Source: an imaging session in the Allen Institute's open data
# Strong gratings nearly silence the cells that report running and rest in the upper layers of visual cortex

In this patch of mouse primary visual cortex, a blank grey screen produced more activity than a slowly moving, high-contrast pattern. On grey, a small set of excitatory neurons fired vigorously according to what the animal was doing, some when it ran and others when it stood still. A strong grating cut the activity of both groups by about 90% and recruited mostly different cells, tuned to the direction of motion. These did not make up the loss. By the grating's final second the summed output had fallen by about 40%, largely because a dozen very active cells had gone quiet.

The exchange was graded with contrast and began to reverse within half a second of the grating's end. It suggests a circuit in which the strength of the image decides which neurons get to fire.

## The circuit and the experiment

Excitatory neurons in layers 2 and 3 receive visual input from layer 4 and the thalamus, along with signals about movement and arousal, and send the result to other cortical areas. Local inhibitory cells regulate them. Somatostatin (SST) interneurons inhibit the excitatory cells, and VIP interneurons inhibit the SST cells. Earlier work with similar gratings found that VIP cells respond at low contrast and SST cells at high contrast, and that layer 2/3 as a whole responds more to faint gratings than to strong ones (Millman et al., 2020, eLife). The present session shows which excitatory cells lose their activity as contrast rises, and what they were signalling beforehand.

The mouse was a 14-week-old female whose upper-layer excitatory neurons, marked by the gene Cux2, carried the calcium indicator GCaMP6f. A two-photon microscope sampled eight planes from 75 to 250 µm deep, each 400 µm across, 9.5 times a second for just over an hour. It captured 664 distinct cell bodies, of which 426 produced at least ten clear calcium transients. Activity below means the average fluorescence increase due to such transients (ΔF/F), an indirect measure that favours bursts of spikes.

The mouse had no task. Head-fixed on a disc, she ran for half of the session, typically at about 48 cm/s. Gratings drifted in one of eight directions for 2 s, with 1 s of grey between them. One block varied contrast from 5% to 80% at a drift rate of 1 Hz (one stripe cycle per second). The next varied drift rate from 1 to 15 Hz at 80% contrast. After six minutes of grey, both blocks were shown again. Of the 1,120 trials, 33 were blanks on which the screen stayed grey, including 11 with the mouse running and 13 with her still.

## On a grey screen, a few cells report running or rest

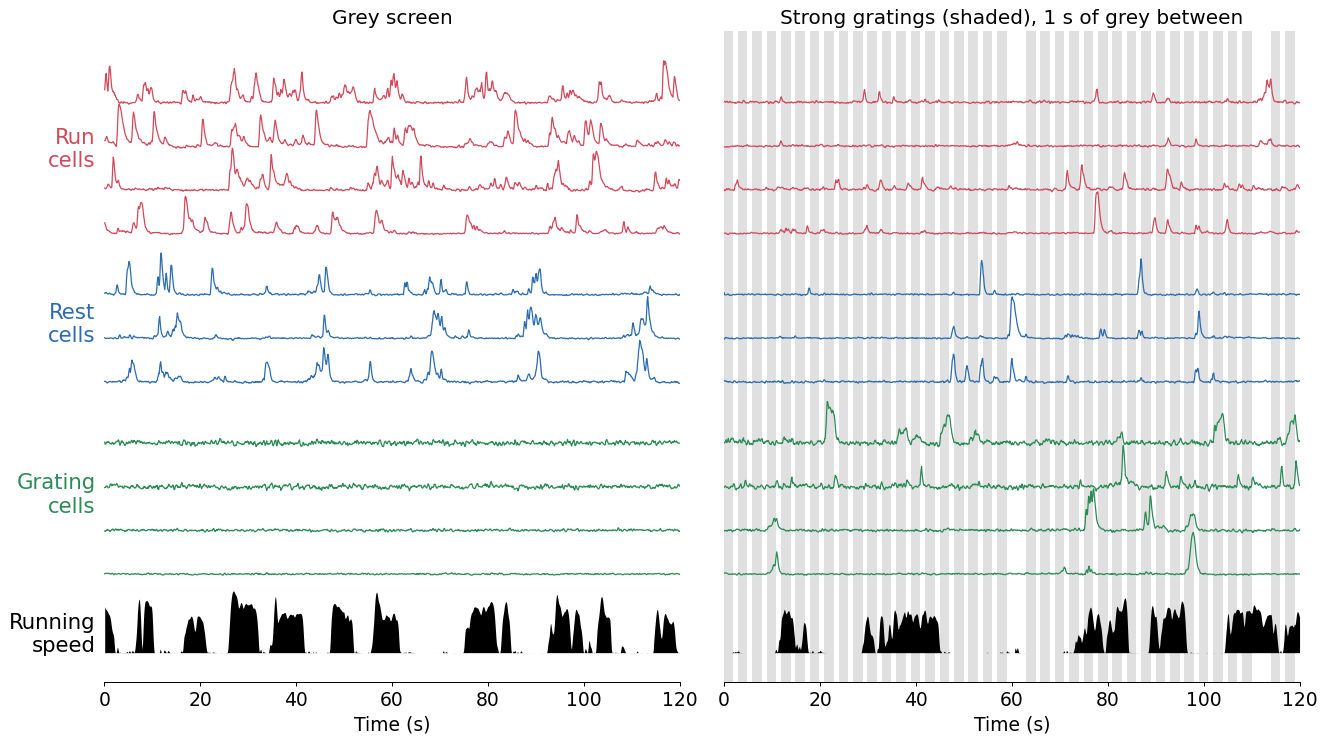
The figure follows the same strongly active example cells through two minutes of grey and two minutes of gratings, with each cell on the same scale in both panels.

During the long grey period, 50 neurons fired preferentially during running and 33 during stillness, where chance would give about two of each. I call them run cells and rest cells. They made up an eighth of the population but produced two thirds of its activity on grey. Activity was so concentrated that fewer than twenty neurons supplied half of the total.

The preferences held at other times in the session. On blank trials, run cells averaged 17% ΔF/F during running and 2% during stillness, while rest cells averaged 13% during stillness and 3% during running. Rest cells were the less dependable group: 22 of 33 kept their preference on blank and very faint trials, against 46 of 50 run cells. The two kinds were intermingled and occurred at every depth.

Run cells rose together with the disc, reaching half their peak about 0.4 s after a run began. Rest cells lost half their activity by about 0.5 s. After a stop they took about a second to recover halfway and two seconds to recover fully.

Movement-related input from the thalamus, other cortical areas or neuromodulatory systems could drive these cells. They need not be motor cells in any strict sense. The screen was lit, and running changes arousal, pupil size and eye position. In darkness, excitatory cells in this area have been found to respond little to running (Pakan et al., 2016, eLife), so steady light may be part of what they need.

## Contrast shuts down both groups

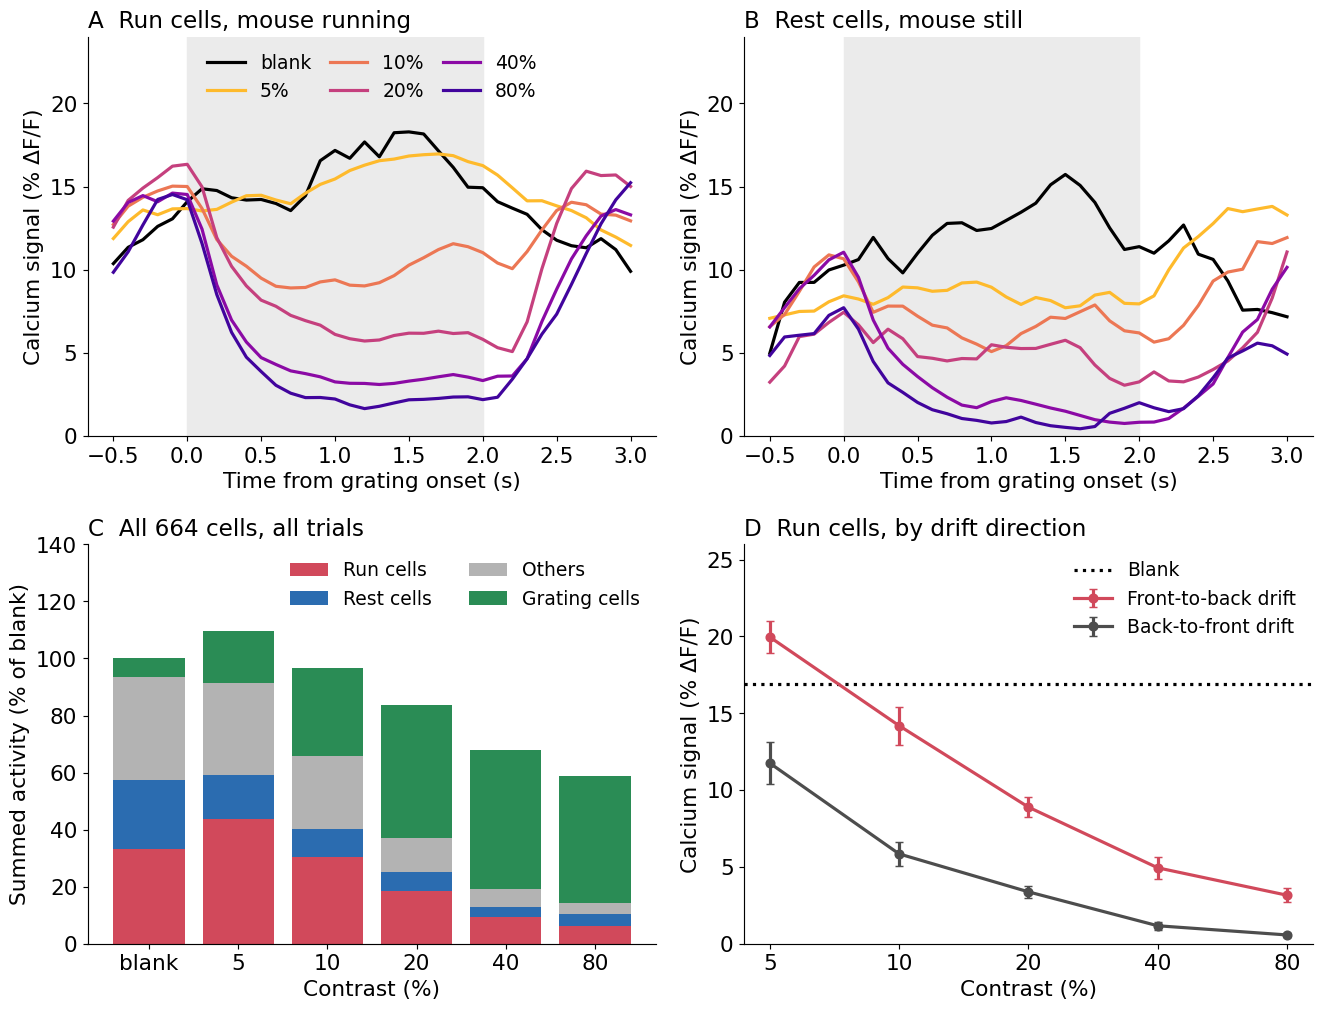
Gratings suppressed run cells even while the mouse ran (panel A). In the grating's final second, the cells retained 97% of their blank-trial activity at 5% contrast, 60% at 10% contrast, 36% at 20% and only 12% at 80%. Rest cells in the still mouse had already lost about a third at 5% contrast, and retained just 7% at the highest contrast (panel B). The run cells' signal halved within about 0.3 s of a strong grating's onset. Because calcium signals decay slowly, their firing probably dropped sooner. Strong gratings more than halved the activity of 44 of the 50 run cells and 24 of the 33 rest cells, relative to blank and very faint trials.

Another 168 neurons, a quarter of the population (a third by a looser criterion), responded to gratings of particular directions and did little on grey. The division was not absolute, since about a third of the run and rest cells also rose above their grey level for some grating. The grating cells gained activity up to about 20% contrast and then levelled off, while the run, rest and remaining cells kept falling (panel C).

Summed activity in the final second of a slow, 80% grating was therefore 59% of the blank level (95% interval 48–73%). That loss came mainly from the most active neurons. With every cell scaled to its own average it was only 18%, and without the dozen cells most active on grey it disappeared, although estimates of firing that include smaller events still showed a fall. It also depended on drift rate. At 4 Hz, grating cells made up most of the shortfall.

Behaviour offers an obvious alternative explanation, because strong gratings made the mouse brake. Her speed fell from about 50 to 29 cm/s within the first 0.8 s, compared with a fall from 51 to 43 cm/s over similar intervals on grey. Yet run cells still lost 83% of their activity on trials when she ran throughout, and braking cannot explain the silence of rest cells in a mouse that was already still. Stray light from surrounding tissue is also an unlikely cause. The suppression removed large transients belonging to individual cells, and at low contrast the surrounding tissue brightened while rest cells dimmed.

The simplest mechanism is inhibition that grows with contrast and reaches excitatory cells whatever their behavioural preference. SST cells are good candidates, given their known preference for strong, large gratings. No interneurons were identified here, however, and a withdrawal of excitation could produce the same picture. Some cells in the retina and thalamus are themselves known to be suppressed by contrast.

## Running remains visible as a change in visual gain

The cortex did not lose track of behaviour when these cells fell quiet. On blank and 5% trials, the simple balance between run and rest cells separated running from stillness almost perfectly, scoring above 0.99 on a scale where 0.5 is chance. During strong gratings that score dropped to 0.73. With each cell given its own weight, however, the whole active population still scored 0.94 on held-out trials. Grating cells alone did about as well, and even the remaining activity of run and rest cells, weighted in this way, scored about 0.9.

Grating cells carried the signal in the size of their responses. Those to a preferred grating were 1.8 times larger during running, and 125 of the 166 cells that could be compared showed an increase. Such amplification is well known in mouse visual cortex. Here the emphasis shifted between two kinds of signal. With nothing to see, running determined which cells fired. With a strong image, running mainly scaled the firing of cells that the image had selected.

## Some run cells favour the motion that running would produce

A neuron that is excited by running and inhibited by visual motion looks like a mismatch detector, a cell that signals when movement fails to produce the expected flow of the scene. Whether such responses are true prediction errors or follow from ordinary visual tuning is debated (Muzzu and Saleem, 2021, Cell Reports). A simple mismatch detector should be silenced best by front-to-back motion, which is what a mouse sees when it runs forward.

The run cells as a group did the opposite (panel D above). At contrasts of 5–20%, they averaged 14% ΔF/F for front-to-back drift and 7% for back-to-front drift. The difference appeared in both halves of the session and persisted when running speed was nearly identical, at 53 and 52 cm/s. Grating cells showed no such bias.

A minority produced the effect. Nine run cells clearly favoured front-to-back drift and none clearly favoured the reverse, but across all 50 the tendency was weak. Those nine fired more to a faint front-to-back grating than to grey, and then declined as contrast rose.

That combination of running, low contrast and front-to-back motion is the profile reported for VIP interneurons by Millman et al. (2020), who also found a slight bias of the same kind in layer 2/3 excitatory cells. Here that bias was concentrated in run cells. My guess is that these nine are excitatory cells especially strongly released from inhibition when VIP cells fire. The direction labels assume that study's convention, and if it applies, the result argues against simple cancellation of expected flow in these cells. It is not a full test of prediction, because the gratings were never coupled to the mouse's movement.

## Suppressed cells return sooner and more strongly after fast gratings

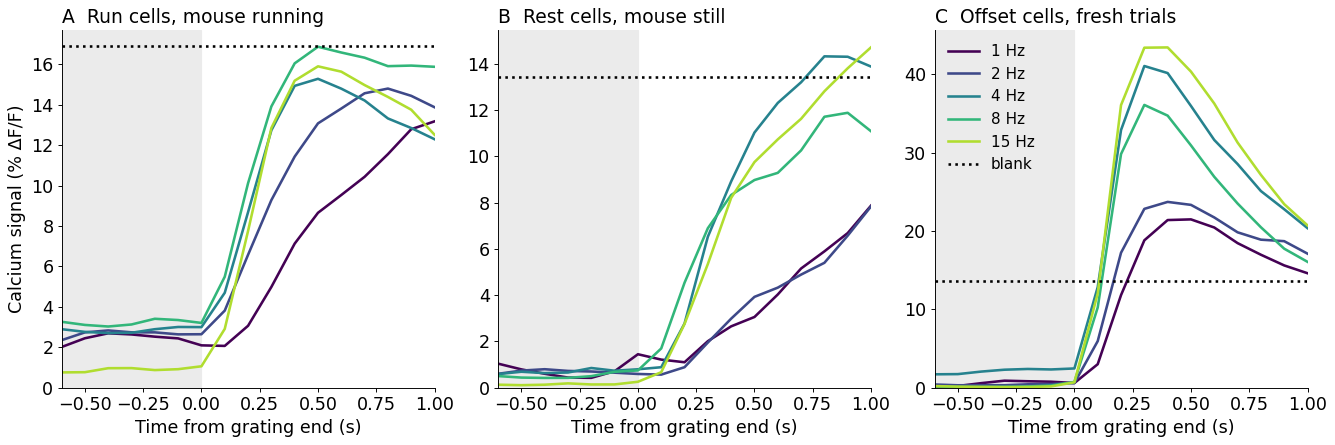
Every drift rate suppressed the run and rest cells, but their recovery depended on what had just been shown. After gratings of 4–15 Hz, the run cells' calcium signal regained half its blank-trial level in about 0.2 s. After a 1 Hz grating it needed half a second or more (panel A). Rest cells were slower and showed the same ordering, at about 0.3 s and 0.9 s (panel B). Estimated firing resumed only about 0.2 s later after slow gratings, and much of the remaining gap arose because firing surged above its blank level after fast ones. Deeper suppression does not explain slower recovery, since 15 Hz gratings silenced the cells most completely and still released them quickly.

A small group overshot dramatically. Eighteen neurons burst when fast gratings ended in the first drift-rate block, and 14 of them did so again in the second, half an hour later (panel C). In that second block the group was nearly silent during the grating and peaked at about 40% ΔF/F some 0.3–0.4 s after it vanished. This was three or more times their blank-trial level and nearly twice their peak after slow gratings. Five of these offset cells were run cells, one was a rest cell and five were grating cells. Offset bursts also occurred when the mouse stayed still.

The burst could be a rebound from inhibition, or a response inherited from retinal and thalamic cells that fire when contrast disappears. For the slow recovery, one guess is an afterimage. A slow grating dwells long enough to leave a striped pattern of adaptation in the retina, which could go on acting like a faint grating. A fast one would adapt all locations about evenly. Slowly decaying cortical inhibition is another possibility.

## The deepest cells prefer faster drift

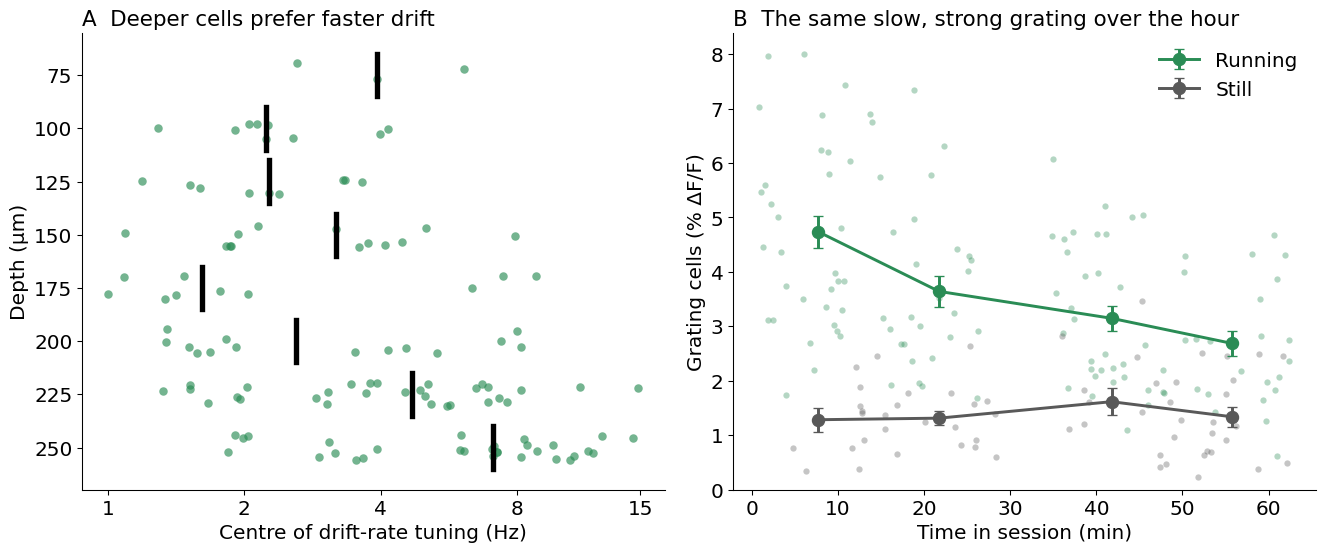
Grating cells changed their preferred drift rate over a short vertical distance (panel A; dots are cells and bars are medians). Among the 118 that responded well in the drift-rate blocks, those between 75 and 200 µm had tuning centred on a median of 2.2 Hz. At 225–250 µm the median was 5.6 Hz. Gratings of 8 or 15 Hz were best for 35 of the 60 deep cells, but for only 12 of the 58 shallower ones.

The rank correlation between depth and preferred rate was 0.45. It was almost the same in each block, and in running and still trials taken separately. The change rested on the two deepest planes and looked like a step below 200 µm. There was no gradient above that depth, and the three cells in the top plane preferred intermediate rates.

A greater share of slow-preferring cells in superficial layers has been noted before (Muzzu and Saleem, 2021). Here the shift occurred within one genetically labelled population. The deepest cells lie nearest to layer 4, which Cux2 also labels, and may receive more direct thalamic drive. Further synaptic steps toward the surface could filter out rapid changes. That explanation is a guess, and response timing gave it no support at this resolution, since deep cells did not rise earlier than shallow ones.

## Preferences hold while response strength adapts

Tuned cells kept their preferences through the hour. Of 147 cells that were clearly tuned in the first half, 79% preferred exactly the same direction in the second half and 90% the same axis of motion. Grating cells' tuning agreed nearly as well between the two halves (median correlation 0.81) as between interleaved trials (0.83). At 1 Hz they also fired in a consistent order, most of them peaking between 0.15 and 0.9 s after onset. That order largely followed the stripes. About four in five well-driven cells peaked again one cycle later, as expected if each fires when a stripe crosses its receptive field.

Response strength was less fixed. During a slow, strong grating, firing in the final second fell to roughly 55–90% of that in the first, depending on how it is estimated from calcium. Adaptation also bridged the gap between trials. A preceding 80% grating reduced the first half second of the response to the next grating by about a third, and the effect had gone a second into that response. Repeating the same direction brought no extra loss. This points to a shared, brief reduction in gain more than to fatigue of the cells that had just fired. Other work links depressing adaptation in these neurons to inhibition from parvalbumin interneurons (Heintz et al., 2022, Nature Communications).

Over the hour, one response declined consistently (panel B). During running, the grating cells' mean response to the 1 Hz, 80% grating fell from 4.7% ΔF/F in the first block to 2.7% in the last. The loss lies between a fifth and a half, depending on how activity is measured and how cells are weighted. During stillness the response stayed between 1.3% and 1.6%, but those trials were too few and variable to establish that the decline was confined to running.

The mouse ran no slower on the later trials. The focus probably drifted, since nearly half the cells changed their resting brightness by more than 10%, but cells of steady brightness showed the decline too. Nor was the cortex generally fading. Taken together, running responses to fainter or faster gratings stayed within about 10% of their first-half values, although individual gratings gained or lost about 20%. The grating that weakened most was the only one present in all four blocks, and it appeared about twice as often as any other combination of contrast and rate. Habituation to the most familiar stimulus is therefore a reasonable guess. This pattern was unexpected and needs confirming in other animals.

## What this says about the circuit

In this one mouse, the upper layers of visual cortex had no neutral baseline. A grey screen engaged a small, very active population that followed behaviour. Faint gratings left much of that activity in place and added visually tuned cells. Strong gratings removed most of it, leaving a sparse visual response that running amplified. The exchange and its timing are measured here, whereas the role of VIP and SST cells is inferred from other experiments. If that inference is right, silencing SST cells should let run and rest cells keep firing through a strong grating.

